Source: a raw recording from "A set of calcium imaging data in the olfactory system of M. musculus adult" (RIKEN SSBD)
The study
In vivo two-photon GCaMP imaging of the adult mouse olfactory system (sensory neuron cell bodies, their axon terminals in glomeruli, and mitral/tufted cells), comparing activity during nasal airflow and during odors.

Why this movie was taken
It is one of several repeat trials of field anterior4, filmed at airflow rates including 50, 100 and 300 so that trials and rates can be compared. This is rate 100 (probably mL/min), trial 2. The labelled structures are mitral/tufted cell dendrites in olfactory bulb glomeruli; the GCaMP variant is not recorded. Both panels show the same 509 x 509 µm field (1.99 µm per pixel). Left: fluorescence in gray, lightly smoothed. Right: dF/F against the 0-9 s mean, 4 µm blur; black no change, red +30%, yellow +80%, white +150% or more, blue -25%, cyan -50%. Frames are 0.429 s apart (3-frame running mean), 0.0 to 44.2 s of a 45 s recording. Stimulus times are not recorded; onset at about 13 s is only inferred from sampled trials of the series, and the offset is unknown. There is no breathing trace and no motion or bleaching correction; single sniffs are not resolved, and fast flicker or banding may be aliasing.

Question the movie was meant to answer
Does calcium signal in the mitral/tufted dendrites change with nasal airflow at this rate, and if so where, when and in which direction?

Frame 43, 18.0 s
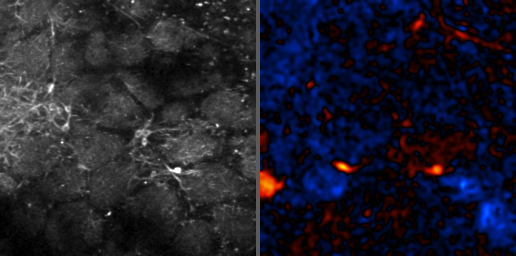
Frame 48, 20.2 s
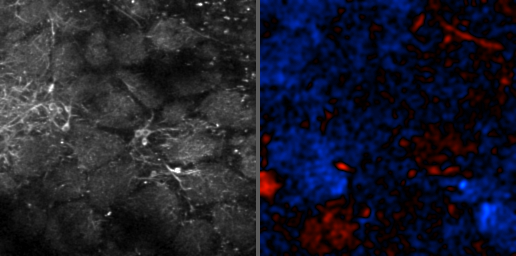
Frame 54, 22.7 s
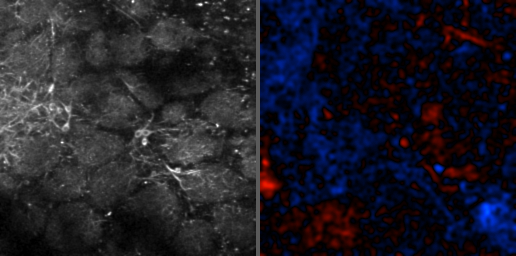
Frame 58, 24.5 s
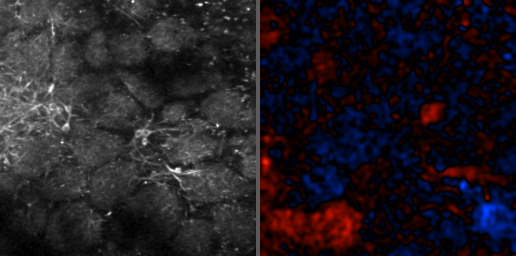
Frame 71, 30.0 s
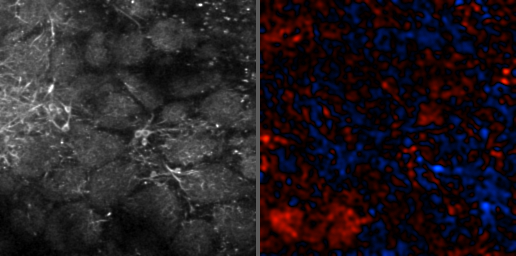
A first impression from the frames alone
Adjacent glomeruli carry an offset-type response, one preceded by a slow ramp during the probable airflow. Seen: both respond weakly at onset. The inner unit then climbs slowly from 18-20 s and stays raised, while the edge unit stays near baseline until about 23.6 s. Both reach about 17% near 25.7 s, then drift apart. The notes report that the edge unit's take-off recurs at the same time in other trials. Inference: the edge unit probably reports the end of airflow and the inner one combines a build-up with an offset response. Rebound from inhibition, or sensory input caused by the pressure change at switch-off, could explain it. Stimulus end is not recorded.

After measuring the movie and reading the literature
One glomerulus brightens when nasal airflow probably stops
In one mouse's smell centre, one input unit brightened abruptly about 11 s after air started flowing through the nose, in all six recordings checked and probably because the air stopped, while its neighbour did so clearly only at the strongest flow.

What cannot be tested comes first. Airflow duration never varies in the movies opened, and neither valve, breathing nor sensory input was recorded. That the event below is airflow ending is an inference, and its mechanism is open.

What is seen is solid for one unit. The dim glomerulus at the lower-left edge brightens abruptly near 24 s in 6 of 6 movies at three flow rates, by 0.16-0.25 in the dF/F panel against pre-stimulus maxima of 0.02-0.04, in all four quarters of the unit. Both panels agree. The three-frame mean blurs timing by about 0.4 s each way and clipping makes amplitude uncertain, but neither could create the step; drift, texture and dim-patch controls do not explain it.

At rate 300 many other glomeruli stay bright and collapse with the steepest fall at 24.02 s in both trials. This internal clock suggests that airflow ended there (about 80%). Against it: the edge unit crosses threshold about 0.9 s later in those trials, rate 50 has no such marker, and in one rate-100 trial the steepest fall of the few sustained pixels came at 19.7 s.

The inner unit is less simple than the first reader proposed. At rate 100 it climbs from an undershoot to above baseline before the event, in 3 of 3 trials. Its further step is marginal there, and neighbouring tissue rises too in two of those trials, so a separate offset response is not established at this rate. At rate 300 it stays suppressed and then rises strongly (2 of 2); at rate 50 it shows no step (1 of 1) while the edge unit does. That dissociation rules out spill-over between them.

Release from suppression is my leading mechanism, but only at about 45%. The edge is clearly below baseline in 5 of 6 movies, and the inner unit steps clearly only when still suppressed. Against it, this very movie shows no clear edge suppression yet a large overshoot, and deeper suppression does not give a higher after-level. An active OFF drive at switch-off is nearly as likely (about 35%), and a breathing change is possible.

OFF and inhibited-then-rebound responses to odor are reported for mouse juxtaglomerular cells and glomerular regions, with a duration test; decrement-preferring mitral/tufted cells are also known. What is left as new is plain airflow as the stimulus, mitral/tufted dendrites, and a neighbour whose offset depends on flow rate. I found no readable report of this, but the probable source paper could not be opened. The claim covers two units in one field, presumably one animal.

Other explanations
1. Active OFF drive from a pressure change or returning air, in the nose or bulb (about 35%). For: overshoot in 6 of 6, not scaled to suppression, present here without clear suppression. Against: the inner offset needs prior suppression (2 of 2 at 300 against 0 of 1 at 50). Not tested: sensory terminals not imaged in these movies.

2. Breathing or brain-state change near switch-off as sole cause (about 12%). For: weak rises elsewhere in rate-50 and rate-100 movies (control patches). Against: large step limited to the edge unit at rate 50 and to the pair at 300. No breathing trace.

3. Recovery at a fixed delay from onset, not tied to airflow end (about 6%). For: one duration only. Against: sharp bend and coincidence with ON collapse at 300.

4. Motion, focus or display artefact (about 2%). For: dim tissue; 300_3 moves near the event. Against: 6 of 6, both panels, all four quarters of the unit, little or opposite dim-patch change.

Spill-over from the edge to the inner unit is excluded as the whole account: at rate 50 edge +0.52, inner -0.04, and the rate-100 inner rise precedes the edge take-off in 3 of 3.

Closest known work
Nearest: PMC3578271 (opened, passages), mouse bulb calcium imaging. Juxtaglomerular cells: 3% OFF, 12% INHIBITED; glomerular regions: 2% OFF, 11% inhibited. OFF latency followed odor duration; 4 of 7 inhibited cells rebounded above prestimulus rate. Same: offset response, suppression and rebound. Left as new: plain airflow as stimulus, mitral/tufted dendrites, and a neighbour whose offset depends on flow rate. Missing here: the duration test they ran.

PMC6397952 (opened, passages): some mitral/tufted cells prefer odor decrements, at constant total airflow. Differs: odor, not airflow.

PMC8059884 (opened, passages): facilitating and suppressive glutamate signals onto mitral/tufted dendrites; an input-side account of rise and suppression. Differs: odor.

PMC3027679 (opened, passages): nasal flow, including deodorized air, changes rat mitral/tufted spontaneous activity. No switch-off overshoot in the passages read.

PMC13116878 (opened, passages): airflow shapes basal glomerular activity; cites airflow responses of sensory axons in about 50% of glomeruli. No offset response in the passages read.

PMC2603598 (title and opening only): airflow responses in fly mushroom body.

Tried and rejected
- "Edge suppressed in all six": withdrawn; 5 of 6, not clear in this movie.
- Inner offset step at rate 100 as a distinct event: withdrawn; marginal, and neighbouring tissue also rises.
- Overshoot scales with suppression: not supported.
- Motion, focus or duplicated frames as cause: rejected.
- 300_3 and 300_4 as copies, suspected from a map correlation of 0.98: rejected; residuals uncorrelated outside the evoked period.
- Strict pixel criterion: passes in 0.52-0.95 of edge pixels, but in only 0.05-0.38 of inner pixels at rate 100, 0.50-0.76 at 300 and 0 at 50.
- Running mean, blur and contrast clipping: they soften timing and distort amplitude, but cannot make a step larger than all pre-stimulus steps in one fixed unit in 6 of 6. The movies are single-plane, neither projections nor trial averages.

